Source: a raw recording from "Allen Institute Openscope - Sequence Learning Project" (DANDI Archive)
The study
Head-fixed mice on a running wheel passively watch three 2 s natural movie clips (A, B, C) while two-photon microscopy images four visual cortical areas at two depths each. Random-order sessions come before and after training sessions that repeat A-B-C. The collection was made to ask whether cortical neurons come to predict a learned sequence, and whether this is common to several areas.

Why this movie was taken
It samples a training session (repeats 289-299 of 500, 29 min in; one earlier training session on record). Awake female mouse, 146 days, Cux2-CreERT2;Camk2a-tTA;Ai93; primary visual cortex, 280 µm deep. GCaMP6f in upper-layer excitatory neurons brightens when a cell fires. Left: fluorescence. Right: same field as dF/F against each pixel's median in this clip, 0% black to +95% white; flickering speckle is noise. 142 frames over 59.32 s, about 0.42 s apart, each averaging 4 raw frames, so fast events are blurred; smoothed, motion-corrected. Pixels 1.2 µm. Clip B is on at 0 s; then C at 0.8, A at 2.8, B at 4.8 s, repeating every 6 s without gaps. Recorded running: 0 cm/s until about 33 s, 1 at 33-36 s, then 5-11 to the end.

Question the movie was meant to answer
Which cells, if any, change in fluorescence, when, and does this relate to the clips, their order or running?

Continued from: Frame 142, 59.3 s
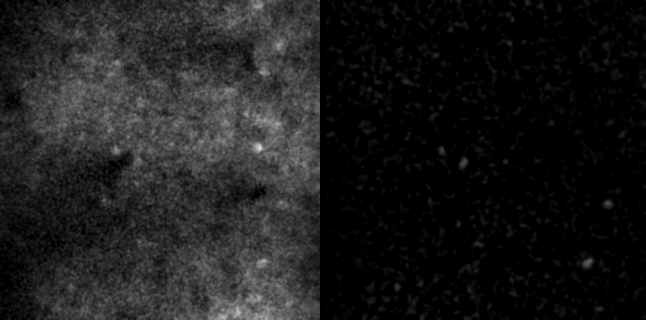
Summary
The upper-layer excitatory cells of visual cortex, here probably deep layer 2/3 near the layer 4 border (PMC7092962), integrate feedforward, recurrent and feedback input, while inhibition keeps firing sparse. GCaMP6f reports spikes as calcium rises that outlast them, and isolated spikes are often missed (PMC8060029). While the mouse sat still (0-33 s), scattered neurons took brief turns, often late in B or in C (12.6-13.9, 18.5-19.8, 23.6-26.1 s). A was usually quiet, but one neuron burst late in A twice (10.5 and 28.6 s). The lower high-resting cell burst from 32.4 s, before recorded walking. Activity then surged at running onset and peaked late in B (36.2-36.6 s), when dF/F averaged over the field was about 11%, against 5% at most before. Active sets changed within a second or two. An upper neuron was strong from 35 to about 42 s and again in the next B and C, and a lower one from 39 to 52 s. Further B responses came at 41-42.5, 47.5-48.0 and 53.9 s. After one last ceiling-level cell at 56.8 s, the population was nearly silent from 58.1 s although running continued. Small simultaneous changes may include axial motion.

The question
The movie answers it partly. Individual neurons clearly change, as the ceiling-level cells at 37.9 and 45.0 s show. Clip relation is clearest in the diffuse signal: leaving out each clip's first 0.5 s, it was lower in A than in both B and C in nine of ten cycles, still or running. One upper soma was active in all four complete B clips from running onset (about 36, 41-42, 48 and 54 s) and in none before, but no neuron followed one phase over all ten cycles. Order and prediction are not answered. The neuron that fired 0.2-0.3 s before B at 10.5 and 28.6 s skipped every other late A, and with fixed order anticipation cannot be separated from late responses or spontaneous firing. The quiet A was not clear in the same field the day before, and in a random-order session three days later A gave more diffuse signal than grey but less than C, so weak A drive is possible without any learned order. Activity rose around running onset, as expected from other work (PMC5030095), but B began at 34.8 s and speed is a 3 s average; near-silence while running (58.1-59.3 s) shows running alone is not sufficient.

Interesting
1. The lower neuron stayed strong for about 13 s across clips, then reached baseline by 56.4 s. This could be sustained recurrent drive, altered intrinsic excitability or slow calcium handling. I am fairly sure of the duration, unsure of the cause. Targeted electrical recording with imaging would show whether spikes continue.

2. Neighbouring somata fired separately: two adjacent cells diverged at 36.6 s, and at 37.0 s an upper-edge cell jumped to the ceiling beside one already strong. Nearby cells may receive different inputs or inhibition. I am moderately sure, given possible axial motion. Volumetric imaging with receptive-field mapping would test it.

3. Two high-resting cells about 30 µm apart burst independently. The upper one fired in C, B and near clip boundaries (19.8, 23.6, 34.9, 37.4-39.5, 45.4 s); the lower one saturated only at 33.7 and 52.2 s, both in A. Their bright rest may reflect high indicator expression, nuclear filling or tonic firing. I am confident that they are separate, not of the cause or of any A preference from two events. Structural imaging, cell-attached recording and more repeats would separate these.

